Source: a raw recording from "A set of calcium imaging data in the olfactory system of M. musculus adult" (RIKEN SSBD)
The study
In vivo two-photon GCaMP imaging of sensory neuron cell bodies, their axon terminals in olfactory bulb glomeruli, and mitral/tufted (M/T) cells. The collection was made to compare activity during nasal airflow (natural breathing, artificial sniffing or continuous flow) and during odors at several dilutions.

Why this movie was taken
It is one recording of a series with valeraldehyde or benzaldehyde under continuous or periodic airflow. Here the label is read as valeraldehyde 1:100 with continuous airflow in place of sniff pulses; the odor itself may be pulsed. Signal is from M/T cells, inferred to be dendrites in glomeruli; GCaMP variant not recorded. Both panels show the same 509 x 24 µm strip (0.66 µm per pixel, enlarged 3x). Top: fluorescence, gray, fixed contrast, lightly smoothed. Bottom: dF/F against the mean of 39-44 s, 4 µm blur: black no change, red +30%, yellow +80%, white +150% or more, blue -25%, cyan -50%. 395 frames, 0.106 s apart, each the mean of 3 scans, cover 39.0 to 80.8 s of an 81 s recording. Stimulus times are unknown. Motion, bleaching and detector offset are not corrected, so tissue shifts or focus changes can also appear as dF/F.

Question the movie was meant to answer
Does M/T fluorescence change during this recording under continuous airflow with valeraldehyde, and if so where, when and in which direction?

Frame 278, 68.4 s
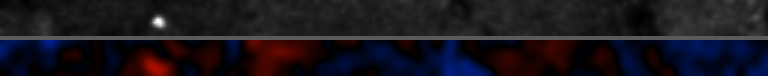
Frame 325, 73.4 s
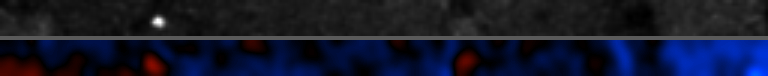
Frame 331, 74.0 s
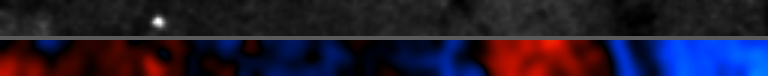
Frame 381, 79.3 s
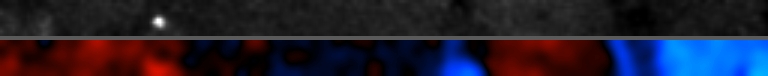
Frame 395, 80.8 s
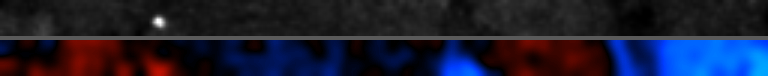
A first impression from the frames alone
Opposite, sharply bordered changes at about 73.2 s, 18 s after the odor response began. Seen: the brighter glomerulus falls smoothly from 73.2 s to about -33% and holds. The farther middle rises about 0.3 s later to about +29%, then relaxes to a plateau near +10%. Borders stay fixed, and the intense spot barely moves. Notes report the same change in repeat recordings. Inference: one glomerulus carries tonic drive that probably comes from nasal airflow, so about a third of its resting fluorescence reflects activity. A neighbour is released or rebounds when that drive stops. The 0.3 s lag and the peak followed by a plateau suggest a network effect, but a separate sensory OFF response would look the same.

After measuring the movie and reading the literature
One glomerulus dims as two brighten, probably airflow-off
About 18 seconds after an odor begins, probably when air through the nose is switched off, one patch of output-neuron dendrites in the mouse olfactory bulb darkens in six of six recordings of the same spot, and a nearby patch brightens just afterwards in the four valeraldehyde recordings.

Missing first: there is no airflow trace, no odor-free flow stop, no sensory-axon movie and no pharmacology, so what follows about cause is inference. All six movies are one field, probably one animal.

Seen: the bright glomerulus right of the dark gap falls sharply in six of six movies and stays low; the territory left of the gap ends higher in six of six. In the main movie the steps are about six to ten times the largest spontaneous step, in a stable image. Averaging three scans per frame blurs timing by about 0.1 s but cannot create opposite, sharply bordered steps, which appear in the gray fluorescence as well as in dF/F.

The first reader guessed that airflow stops. The periodic-flow movies of the same field support it: the 0.6 s sniff rhythm, present since 39 s, disappears at the moment of the fall in two of two, and the event follows odor onset by 18.1-18.4 s in six of six. Tonic, flow-dependent activity in the right glomerulus is then the natural reading of its fall.

The rise is less simple. In four of four valeraldehyde movies it starts 0.14-0.30 s after the half-fall. In the two with continuous flow the riser first dips, as if it too lost some excitation; a second glomerulus at the far left dips and rises later. Release from flow-driven suppression fits, but so does an OFF response, because the riser is still decaying at the end of all four movies. An argument I had favoured, that the per-sniff climb merely continues after the last sniff, failed when tested: it held in one of two periodic movies and was confounded by sniff excitation.

The specific idea that the right glomerulus inhibits the riser is not supported. After benzaldehyde the riser starts 0.95 and 2.14 s before the half-fall, in two of two movies, and the left riser does not rise at all although the right glomerulus falls. Those early rises may be recovery from the odor. Ongoing fluctuations under continuous flow show no negative correlation. Residual odor is unlikely for valeraldehyde, since its strongest territory falls at the stop in four of four. Reduced sensory input during flow remains a strong rival.

The nearest opened paper, PMC3027679, shows rat mitral/tufted cells driven by odorless airflow and mostly silent without it; PMC6597857 shows clean-air excitation and suppression of tufted cells. What remains unreported in the passages I read is the joint, opposite-signed, glomerulus-bound pattern at flow stop. The likely source, Iwata and colleagues 2017, was not readable and may show it.

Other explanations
1. Separate sensory OFF response, or pressure/flow change at valve closure: about 25%. For: riser decays after its peak; brief transient in several territories at flow stop in 2 of 2 Bz. Against: elevation lasts at least 7 s in 4 of 4 Val.
2. Suppression at the input during flow (less glutamate release): about 30% as the mechanism of release. For: MT suppression in vivo is nearly always matched by glutamate suppression (PMC8059884). Not tested here.
3. Residual odor building up when flow stops: about 10%. For: the risers respond to valeraldehyde. Against: the strongest valeraldehyde territory falls in 4 of 4.
4. Slow recovery from the odor coinciding with flow stop: under 10% in Val (sharp onset locked to the stop), but LIKELY contributes in Bz, where the riser starts early in 2 of 2.
5. Motion, focus, gain, bleaching: under 3% in Val; less well excluded for riser details in Bz.
6. Hemodynamic: under 5%; onset in 0.1-0.3 s, sharp borders, opposite signs.

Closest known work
Nearest: PMC3027679 (opened, passages). Rat, deodorized airflow ON versus OFF: 12 of 45 M/T cells air-sensitive, 9 of the 12 silent without flow. Same: air alone drives M/T cells and its absence removes that. Differs: single units, ON/OFF comparison, no neighbouring glomeruli rising at flow stop in the passages read.
PMC6597857 (opened, passages): clean air excited 22/231 and suppressed 21/231 superficial tufted cells (2/89 mitral cells suppressed). Same: both signs. Differs: phasic, no maintained flow-off step.
PMC8059884 (opened, passages): inhalation can lower glomerular glutamate; supports an input-level rival. No flow-off step.
PMC3578271 (opened, passages): juxtaglomerular OFF responses to odor offset, not airflow.
PMC7378796, PMC3610170 (opened, passages): respiration locking; no flow-off rise in the passages.
PMC4801895, PMC6367436: abstracts only, lateral inhibition.
Left as new: opposite-signed, glomerulus-bound changes seen together when flow apparently stops, and their different timing after benzaldehyde.

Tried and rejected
Came out against my reading: continuation of the per-sniff climb (1 of 2 periodic movies, confounded by sniff excitation), withdrawn. Stable new no-flow plateau: riser still falling in 4 of 4 Val. Anti-phase riser/faller modulation: not found; both are sniff-locked, riser peaking about 0.1 s EARLIER (60-65 degrees), ambiguous between early excitation and delayed inhibition. Negative steady correlation: not found, weak test in noisy frames. Riser dip: clear in 2 of 2 continuous Val, 1 of 2 periodic, absent in 2 of 2 Bz. One null column in a check (early window) returned nan; only the 66 s-to-stop null was used.
Rejected: motion/focus, gain/bleaching. Processing: frames average 3 scans (0.1 s) and are lightly smoothed; that blurs lags by about 0.1 s but cannot make opposite steps. The file starts at 39 s, so flow onset and the pre-flow level are cut off. The dF/F baseline (39-44 s, flow on) sets the zero, not the steps. Display floor and gamma make percentages uncertain. The riser borders are fixed and the step is in the gray panel too.

